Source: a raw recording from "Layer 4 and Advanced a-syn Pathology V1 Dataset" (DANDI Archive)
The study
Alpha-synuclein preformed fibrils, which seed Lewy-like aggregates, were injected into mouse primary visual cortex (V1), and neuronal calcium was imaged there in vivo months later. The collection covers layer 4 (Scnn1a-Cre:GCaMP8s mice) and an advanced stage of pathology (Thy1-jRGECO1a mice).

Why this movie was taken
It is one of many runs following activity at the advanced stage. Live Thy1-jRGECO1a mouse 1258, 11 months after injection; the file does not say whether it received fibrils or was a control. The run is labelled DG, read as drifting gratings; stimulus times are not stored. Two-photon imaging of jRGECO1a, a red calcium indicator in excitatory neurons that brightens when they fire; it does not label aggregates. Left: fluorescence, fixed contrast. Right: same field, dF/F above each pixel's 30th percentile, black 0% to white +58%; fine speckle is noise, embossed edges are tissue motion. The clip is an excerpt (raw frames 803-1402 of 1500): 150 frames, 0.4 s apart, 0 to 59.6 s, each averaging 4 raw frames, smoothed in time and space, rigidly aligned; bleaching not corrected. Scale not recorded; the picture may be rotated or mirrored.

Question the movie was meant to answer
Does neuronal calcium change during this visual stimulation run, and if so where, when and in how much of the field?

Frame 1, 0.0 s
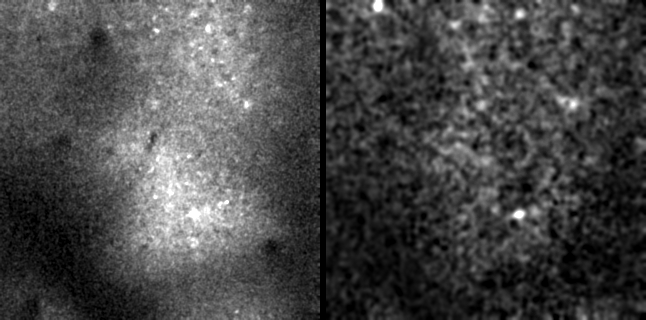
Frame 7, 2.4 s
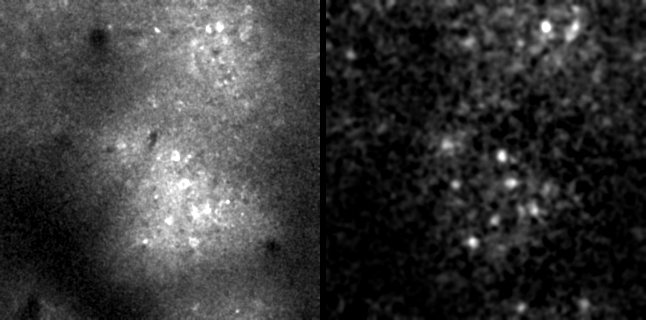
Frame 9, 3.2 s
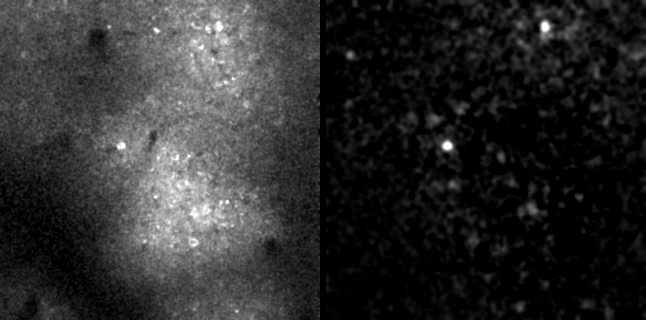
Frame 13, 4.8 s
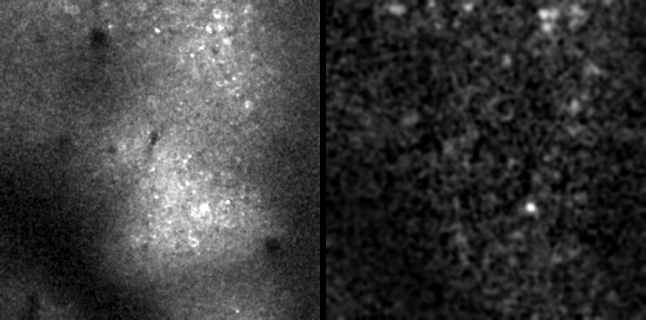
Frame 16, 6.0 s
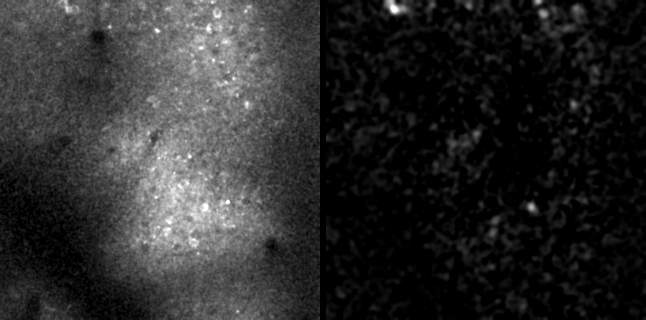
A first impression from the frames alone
The two large network episodes are about 32 s (eight 4-s cycles) apart and share some of the same local sites. Seen: the clip opens with high diffuse dF/F and three strong compact sites. About eight cycles later the only other large wave occurs (32.0-33.6 s). The flank element is raised again at 32.0 s, the border source from 32.4 s, and the low-cluster element at 33.2 s, at the same places. The low-cluster element is also active at 16.8-18.0 s, near the midpoint. Established: drifting-grating sets often use eight directions, and opposite directions share an orientation. Inference: one item in a repeating eight-item sequence might drive an unusually large response, with a half-sequence repeat at a cell preferring that orientation. That would make the wave a stimulus response, whereas the notes invoke added arousal. Against it: only two episodes exist, the first is cut off at its start, the strongest somata of the second wave are not seen in the first, the low-cluster site does not return near 49 s, and the flank element also fires at other times.

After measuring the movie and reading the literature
Two field-wide activity surges 32 seconds apart
Two large surges of activity about 32 seconds apart cross one imaged patch of mouse visual cortex, but they recruit the same spots no more often than chance, and whether the visual stimulus or a change in the animal's state caused them cannot be settled from this excerpt.

What could not be tested comes first. Cause needs the frames outside this excerpt, the stimulus order and running or pupil records; none is available. One pair of events, the first cut off by the clip start, cannot establish an interval.

What is seen is clear. One patch of visual cortex in one mouse shows two large surges in 59.6 s. The first is already high at the opening frame; the second reaches 27% at 32.4 s, three times the largest ordinary cycle, and raises all 64 blocks. Its rise scales with tissue brightness, so it is not stray light. Averaging four frames and smoothing over neighbours blurs onset by about 0.4 s, so travel cannot be judged; the excerpt's edge makes the first peak and the spacing uncertain. Neither step would create a surge, and the left panel shows it too. A gain change is not fully excluded because the rise is so proportional, but cells and blocks behave individually.

The claim of shared local sites holds only for three chosen sites, one of which is active in 55 of 150 frames. Over 182 sites, 39 join both surges where 42 are expected by chance.

Is it the stimulus? Evidence is mixed. A 4-s rhythm occurs in five of five grating runs, but a much weaker one at nearly the same phase occurs in the spontaneous run, and part of it in the main movie looks like a constant offset. In rec_430, another mouse, cells repeat at 32 s beyond 500 of 500 shuffles, but only 17 of 120 cells prefer that lag, near chance; the main movie shows no significant repeat (p=0.24). A half-sequence repeat at 16 s stands out nowhere.

The wave's slot ranks first of 15, second of 15 and third of 14 by evoked rise in the three sibling runs on the same clock (p=0.0015 to 0.05). I noticed this before testing it, each run offers one cycle, the absolute level does not reach significance (p=0.08), shifted windows still succeed, and the 12-month run gives no support. It is a lead, not a finding.

The best account is a widespread state change, about 80% likely, with a stimulus trigger possible in less than half of that. Grating-evoked, state-dependent, field-coherent neuropil activity is known in mouse V1 (PMC5519560), and locomotion raises grating responses. Tissue shift peaks just after the second surge, compatible with movement that was not recorded. Nothing here bears on synuclein pathology: the injection is unknown. Looking near raw frames 160, 480 and 1440 would decide whether the slot matters.

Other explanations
1. State event with chance 32-s spacing, 45%: for and against as above; one pair cannot show an interval.
2. State event triggered or boosted by one item of an eight-item order, 35%: slot ranks and the rec_430 repeat for; chance cell overlap and non-blind test against.
3. Pure stimulus response, 8%. Against: amplitude, chance cell overlap, no 32-s cell repeat here (p=0.24; 0.43 without the episodes).
4. Half-sequence (16-s) orientation repeat, 3%. Same-cell correlation at 16 s is 0.022-0.024 in 702, 703 and 430, inside the range of other multiples of 4 s; the opposite slot ranks 0.44-0.48; the low-cluster burst at 16.8-18 s does not return near 48-50 s.
5. Instrument gain or laser-power change, 5%. For: the rise is strikingly proportional, 26-28% in all brightness classes. Against: blocks differ (18-39%) and single cells rise and fall separately.
6. Motion, focus or splice, 2%: residual shift under 0.5 px.
7. Fibril-driven hypersynchrony, 2%: injection status unknown, no identified control.

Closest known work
Nearest: PMC5519560 (passages opened). Drifting gratings in mouse V1 evoke neuropil responses, and shared neuropil fluctuations are coherent over at least 200 um and depend on brain state. Same: field-wide neuropil signal under gratings. Differs: other indicators, no 32-s pair. What remains new here is only the possible link of a surge to one sequence slot, which is unproven.
PMC5030095 (passages opened): locomotion raises excitatory responses during gratings, roughly doubling activity; locomotion was measured there.
PMC6181368 (passages opened): Thy1-jRGECO1a V1, gratings in eight directions, anesthetized; no network surges in the passages read.
PMC8643497 (passages opened): striatal fibril seeding raises activity and whisking-related synchrony in somatosensory cortex; known groups, different area.
PMC8376248 (passages opened): recurring V1 ensembles under one grating orientation.
PMC5883328 (abstract only): arousal effects depend on modality.

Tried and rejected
Per-cycle cell patterns in the main movie: no 32-s repeat (r -0.06, p=0.35). Simulated strong repeats in 20% of cells were found in 95% of trials, but in 10% of cells only 55%, so weak repeats could be missed. The same test in rec_430 gave p<0.0002 among about 54 tests, and both cell halves p=0.0025 and 0.002, but also p=0.0005 with windows moved by 1.6 or 2.4 s, so it is not specific to stimulus onset.
Pixel-map lag test: no 32-s repeat in any of six movies, including rec_430. It did not find the case that the cell test finds, so its nulls carry little weight.
Field response at 32-s lag: r=0.40, -0.06, -0.55, 0.55 in 702, 703, 597, 430, on six pairs each.
Same-cell 32-s peak against neighbouring lags: t=0.96 (702), 2.51 (703), 0.33 (707), 1.29 (597), 3.5 (430).
Slot test leaving one sibling out: p=0.013 to 0.043; window moved 2.4 s p=0.38, 3.2 s p=0.99 by evoked rise; level measure p=0.079 (0 s), 0.0145, 0.008, 0.018, 0.90 (3.2 s). The 12-month run, with its clock moved 2.4 s, gave ranks 0.10 and 0.97 in its two slot cycles: no support, though its slot numbering is uncertain.
Autocorrelation without drift removal in a check was dominated by lag 1. Matching cells between runs of mouse 1258 failed: different fields (r about 0.10).

